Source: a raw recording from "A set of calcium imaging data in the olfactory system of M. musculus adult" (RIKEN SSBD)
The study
In vivo two-photon GCaMP imaging of the adult mouse olfactory system, from sensory neurons to mitral/tufted cells, comparing activity during nasal airflow (natural breathing, artificial sniffing or continuous flow) and during odors at several dilutions.

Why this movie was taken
It is one recording of a series pairing guaiacol 1:1000 or acetophenone 1:100 with periodic or continuous airflow; this one is guaiacol, periodic. It was not chosen for its content and may be uneventful. Odor, dilution and airflow (one artificial sniff per 0.6 s) are inferred, mainly from file labels; mitral/tufted dendrites in glomeruli are also inferred, and nothing in the frames is labelled. GCaMP variant unknown. Both panels show the same 509 x 24 µm strip, 0.66 µm per pixel. Top: fluorescence, gray, fixed contrast. Bottom: dF/F against the 47-52 s mean, 4 µm blur: black no change, red +30%, yellow +80%, white +150% or more, blue -25%, cyan -50%. 207 frames, 0.106 s apart, each a mean of 3 scans, cover 47.0-68.8 s of a 76 s recording. Odor times were not recorded; onset near 54 s is inferred from other trials' signals and may not hold here. No motion or bleaching correction; detector offset not subtracted.

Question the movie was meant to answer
Does fluorescence in this strip change during the recording, and if so where, when and in which direction?

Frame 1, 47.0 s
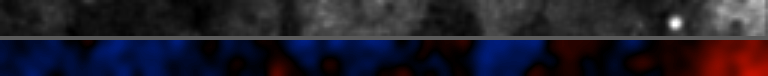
The strip probably crosses several glomeruli of the olfactory bulb, where sensory axons expressing the same odorant receptor converge and excite mitral and tufted cell dendrites through glutamate. Depolarised dendrites admit calcium through voltage-gated channels and NMDA receptors, and GCaMP brightens as it binds that calcium. Periglomerular and short-axon cells inhibit the sensory terminals and the dendrites, so an odor can raise activity in one glomerulus and lower it in another. Airflow matters by itself: in other work, moving air entrains sensory neurons even without odor, at least partly through mechanosensation [PMC7378796], and each sniff can pace the bulb. The experiment asks how guaiacol adds to that rhythm, with one artificial sniff about every 0.6 s.

The system is presumably still in its pre-odor state, with resting activity differing between regions. Broad patches of moderately bright neuropil, probably glomeruli, are separated by darker gaps that may be vessels or poorly labelled tissue. The bright patch at one end sits roughly 15% above its own 47–52 s mean, while several others lie slightly below theirs. That could reflect airflow-driven or spontaneous activity, or tissue movement; one frame cannot separate them. The compact, intense spot near that patch barely departs from baseline, and its brightness alone does not indicate activity.

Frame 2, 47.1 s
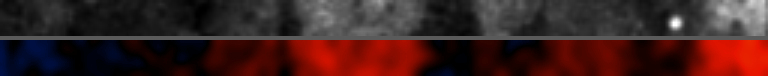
Several glomeruli probably took up calcium together within about 0.1 s, as expected if one artificial sniff had just reached the nose. The large central glomerulus swings from slightly below its 47–52 s mean to roughly 20% above it, and its raw fluorescence brightens too. The end glomerulus, already raised at about +15%, climbs to nearly +30%, so it may lead the central one by up to a frame. Neighbouring neuropil rises weakly, while the opposite end stays near or below baseline.

A likely cause is a synchronised volley from sensory neurons, releasing glutamate onto mitral/tufted dendrites. Different strengths and timing could reflect each glomerulus's airflow sensitivity and local inhibition. The rise largely respects glomerular borders, and the compact spot holds its position, which argues against sideways movement but not a small focus shift. The dips at 47.0 s may therefore be a between-sniff trough rather than lasting suppression; recurrence every 0.6 s would support this.

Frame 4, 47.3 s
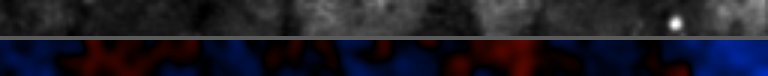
The calcium rise ends almost as quickly as it began, and the glomeruli drop out in sequence. The end glomerulus falls first, from about +30% to +10% and then to roughly 12% below its mean. The central glomerulus stays raised for one more frame, then falls to near or slightly below baseline. This order supports the end glomerulus leading by up to about 0.1 s. The smaller glomerulus beyond the dark gap stays modestly raised, so it may respond later or clear calcium more slowly.

After a sniff-driven volley, transmitter release would wane, local inhibition could repolarise the dendrites, and pumps and exchangers would remove calcium. Different delays could reflect each glomerulus's receptor input and inhibition. However, the central drop of about 20% within about 0.1 s is fast for many GCaMP variants, so a focus shift locked to the airflow may contribute; the bright spot, saturated in the display, is a poor test. One cycle cannot establish sniff-locking.

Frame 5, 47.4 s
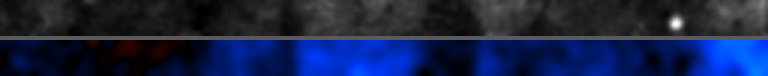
The responsive glomeruli now sink toward a calcium low, as expected between sniffs if sensory input is paced by airflow. The central glomerulus drops from near its mean to about 20% below it, and the end glomerulus deepens to nearly 30% below. The smaller glomerulus beyond the dark gap, still raised a frame ago, is only now passing below its mean, to about −10%. It is the last of the three to fall, which favours a later response over much slower clearance.

With less glutamate arriving, mitral/tufted dendrites probably repolarise and extrude calcium, perhaps helped by periglomerular inhibition. A value below the mean does not prove suppression, because that mean includes the sniff peaks. The neuropil at the opposite end stays near baseline, with a faint positive patch, so a uniform light loss is unlikely. Local focus change remains possible given the fast drop. If sniffs drive this, a new rise should begin around 47.6–47.7 s.

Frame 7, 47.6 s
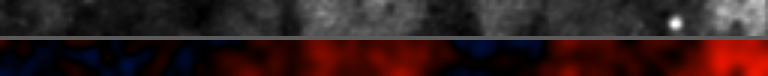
A second calcium rise sweeps the responsive glomeruli about 0.6 s after the one near 47.0 s, as expected if each artificial sniff drives a fresh volley from the sensory axons. The end glomerulus leads again: it begins recovering while the central one is still about 17% below its mean, then reaches roughly +25% as the central one swings to about +10%. The smaller glomerulus beyond the dark gap lags, sinking to about −17% before returning only near baseline.

The repeated order suggests each glomerulus has its own sniff phase. In other work, inhalation-driven glutamate input to mitral/tufted dendrites already differs in latency and duration between glomeruli [PMC8059884], and local inhibition can add to that; here the cause is a guess. Staggered timing, with the opposite end staying near baseline, weakens a uniform focus shift as the explanation, though airflow-locked tissue movement remains possible. Two cycles support pacing without proving it.

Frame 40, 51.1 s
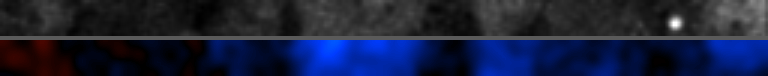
The glomeruli are still cycling with airflow: a full calcium rise and fall fits into 0.6 s, and each glomerulus keeps its place in the order. The end glomerulus is first to rise and first to fall, the central one follows by about 0.05 s, and the smaller one beyond the dark gap peaks last, another 0.05 s later and near +20% at 50.8 s. Its near-baseline value at 47.6 s was therefore probably mid-rise, not a weak response.

By 51.1 s the central glomerulus is back in its trough, around 20% below its mean, while the end one is already recovering. Peaks and troughs resemble those near 47 s, so neither adaptation nor an added odor response is evident. In a companion recording of the same strip with continuous airflow, this rhythm is almost absent, so pulsed air, not heartbeat or free-running breathing, sets it.

The stable phase lags suggest receptor-specific drive and local inhibition acting on each sniff. The far opposite end swings by only about 3–5%, roughly in antiphase, which could be lateral inhibition, differently timed input or airflow-locked tissue movement; these frames cannot separate them.

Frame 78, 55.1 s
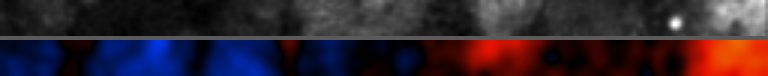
Guaiacol has probably reached the nose, because one sniff now drives some glomeruli far beyond the airflow rhythm. The weakly modulated neuropil between the smaller glomerulus and the compact spot rises first, at 54.6 s. It reaches roughly +100% at 54.7–54.8 s, with sharp borders suggesting a glomerulus of its own. The smaller glomerulus follows at about +70%, and the end one, formerly the leader, peaks last near +65% at 54.9–55.0 s. By 55.1 s the first responder is almost back to its mean, while the end one remains around +40%.

Receptor affinity and local inhibition probably set this new order, with stronger sensory input recruiting dendrites sooner. The central glomerulus recovers from about −25%, its usual trough, only to near its mean, losing its usual positive peak, and neuropil toward the opposite end dips by about 10–15%. Periglomerular and short-axon cell inhibition could explain both: short-axon cells link glomeruli, and both cell types inhibit mitral cells [PMC6565375]. A shifted sniff phase is also possible. The rapid odor-sized decay weakens my earlier concern that fast falls required a focus shift.

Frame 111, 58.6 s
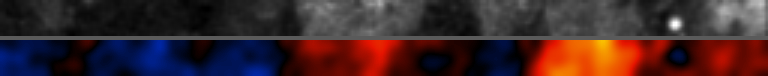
By 58.6 s the odor response has probably settled into a sustained pattern, with guaiacol changing the strength, floor and timing of each glomerulus's sniff cycle. The first responder still swings with airflow, from about +10% at 58.2 s to +93% at 58.4 s, and every peak since the second sniff has been near +90%, so its receptors are probably still being driven with little adaptation. The end glomerulus now peaks alongside it, but its peaks have slid from about +65% to +37%, and it dips to about −12%; adaptation or growing inhibition would fit.

The smaller glomerulus, near +70% at the first odor sniff, fell to about +16% at the next and now ranges from about its mean to −22%; fast adaptation or periglomerular inhibition could explain this. The central glomerulus has regained peaks of about +20%, and its trough is now near its mean rather than −20 to −25%, so its dampened peak at 55 s was not lasting inhibition. It also peaks about 0.2 s after the end glomerulus, up from 0.05 s before the odor, perhaps from delayed drive or inhibition early in each sniff. Neuropil toward the opposite end stays about 10% low, consistent with sustained inhibition, though bleaching or focus drift could contribute.

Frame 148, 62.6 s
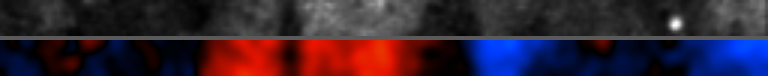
The strong guaiacol drive has stopped and the balance of activity has reversed within one sniff, probably because the odor has ended, although its timing was not recorded. The first responder gave a last full response of about +90% at 60.2 s, fell to its mean by 60.65 s and now moves only about 10% either way. The end glomerulus still follows each sniff, but its peaks have dropped from about +30% to −10%; its trough, near −30%, is no lower than before the odor, so its excitation has weakened more than its floor has sunk. The smaller glomerulus keeps its low range.

As the drive stopped, two glomeruli stepped up together at 60.8–60.9 s. The central one rose from about +15% to nearly +50%, and by 62.6 s it swings between about +20 and +40%. Its neighbour across the narrow dark gap, held at or below its mean during the odor, jumped to +40% and now swings from its mean to about +35% with each sniff, peaking roughly 0.1 s earlier. The same step occurs in a repeat guaiacol trial as the first responder falls silent, which ties it to the end of the drive. Release from lateral inhibition is a likely cause; in other work, mouse bulb glomeruli show opposite-signed activity after odor offset, proposed to come from such release [PMC13066794]. The central glomerulus was already excited during the odor, so it may have been driven and restrained at once.

The lowered neuropil farther along returned to baseline with the same step, so bleaching is an unlikely cause of its earlier dip. Focus drift would not readily explain this sharply bounded, sniff-timed switch.

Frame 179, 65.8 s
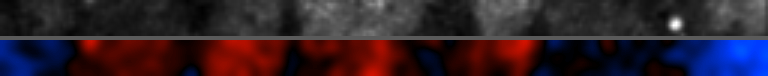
The bulb is partly returning toward its airflow rhythm, but glomeruli are recovering at different rates. The smaller glomerulus again swings from about −20% to +16%, close to its pre-odor range, and the first responder stays within roughly 12% of its mean, suggesting that guaiacol drive has gone. The central glomerulus's enhanced activity is fading steadily: its peaks fall from about +38% at 63.4 s to +27%, +23% and finally +10% at 65.8 s, and its trough is back at its mean. Its neighbour across the narrow gap now ranges from slightly below its mean to about +27%. Waning rebound or slow clearance of odor-driven excitation would both fit.

The end glomerulus still follows each sniff but only between about −8% and −34%. That floor is only slightly below its pre-odor trough, so what is missing is its positive peak: its sensory input probably arrives but excites the dendrites less, through adaptation, inhibition or weakened transmission, though local focus drift is possible. Timing has not reset either: the central glomerulus peaks more than 0.1 s after the end one, twice its pre-odor lag. The smaller glomerulus keeps nearly its old delay, so it now rises and falls before the central one. Drive and inhibition of the central glomerulus probably remain altered.

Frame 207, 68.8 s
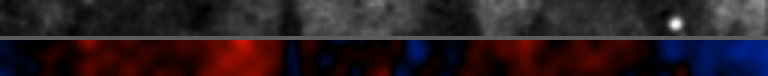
The bulb continues to recover, but each glomerulus does so separately rather than through one shared rebound. The central glomerulus has lost its enhanced activity and gone past it: its trough is back to about −20%, as before the odor, but its peaks since 66.4 s reach only about its mean, and it is again at its mean at 68.8 s. Its neighbour across the narrow gap still climbs from near its mean to about +20–30% with each sniff. My waning explanation at 65.8 s therefore does not fit this neighbour, and a common release from inhibition cannot account for both time courses; lasting changes in its own drive or inhibition could explain it.

The end glomerulus rises from about −34% to just above its mean between 68.4 and 68.7 s, then falls first as the central one still rises. Its peaks have climbed sniff by sniff from −10% while its trough has stayed near −35%, so its sensory volley is probably strengthening. The central glomerulus has also moved back toward its earlier timing, now peaking about 0.08 s after the end one. The first responder keeps a modest swing (about −12 to +12%), while the far opposite end again peaks in antiphase. By the movie's end, airflow pacing persists, but the bulb has not fully returned to its pre-odor state.

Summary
Sensory axons sharing a receptor converge on glomeruli and release glutamate onto what are probably mitral/tufted dendrites; GCaMP reports the calcium that follows, while local interneurons inhibit both partners. From 47 to about 54.5 s, airflow alone paced the bulb: glomeruli rose and fell every 0.6 s, the end one first, the central one next and the smaller one last. In companion trials with continuous airflow this rhythm is almost absent. At 54.6 s guaiacol probably arrived. A weakly modulated glomerulus jumped to about +100%, the smaller one to +70% and the end one to +65%, while the central one lost its positive peak for about a second. The first responder then followed each of ten sniffs near +90%; the smaller glomerulus fell back after one sniff, and the end one declined gradually.

At about 60.6 s the drive stopped, and at 60.8–60.9 s the central glomerulus and its neighbour stepped up together. The central one peaked near +48%, then declined over about 5 s; from about 66 s its peaks reached only about its mean. Its neighbour kept peaks of +20–30%, and the end glomerulus kept its sniff rhythm with reduced peaks.

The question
Yes, fluorescence changes, in both directions and in different places. Before about 54.5 s, central, smaller and end glomeruli swing around their means each sniff (roughly ±20, ±15 and ±28%). Strong increases begin at 54.6 s in the first responder, the smaller and the end glomerulus, while neuropil toward the opposite end falls by about 10% until 60.8 s. The central glomerulus and its neighbour rise at 60.8 s; the end glomerulus then runs low, and the central one falls below its mean from about 66 s. A repeat guaiacol trial shows nearly the same sequence about 0.4 s later. The movie answers where, when and direction clearly, but cause only partly: odor times are unrecorded, and motion and focus are uncorrected, although the strip barely shifts sideways.

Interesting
1. The central glomerulus has a step-like response at about 60.8 s, decaying to its mean by about 66 s, then a low phase. It begins within about 0.3 s of the end of the first responder's drive, here and in the repeat trial. It could be an odor-off rebound; in other work, mouse bulb glomeruli show opposite-signed activity after odor offset [PMC13066794]. Because this glomerulus was already raised during the odor, late excitation or unmasked drive is also possible. I am confident of the time course, not the cause. Varying odor duration with recorded valve times would test whether the step follows odor offset; blocking GABA receptors would test rebound.

2. The central glomerulus's sniff timing changes with the probable odor: it trails the end glomerulus by 0.05 s before, 0.22 s during and 0.10–0.14 s afterwards, shortening to 0.08 s by the end. The smaller glomerulus keeps a lag of 0.06–0.10 s, so the central one falls behind it. Timing may carry odor information or a trace of recent odor. I am fairly sure of the shift, which recurs in the repeat trial, despite 0.1 s sampling. Faster imaging with clean-air controls would test it.

3. After 61 s the end glomerulus loses its positive peaks while its trough stays near its pre-odor level, slowly recovering by 68.7 s. The repeat trial shows the same, so chance focus drift is unlikely. Weakened sensory drive, adaptation or presynaptic inhibition could be responsible; confidence is low. Imaging sensory terminals and dendrites together, then blocking GABA-B receptors, which raises sensory glutamate release in other work [PMC8578712], could separate these.

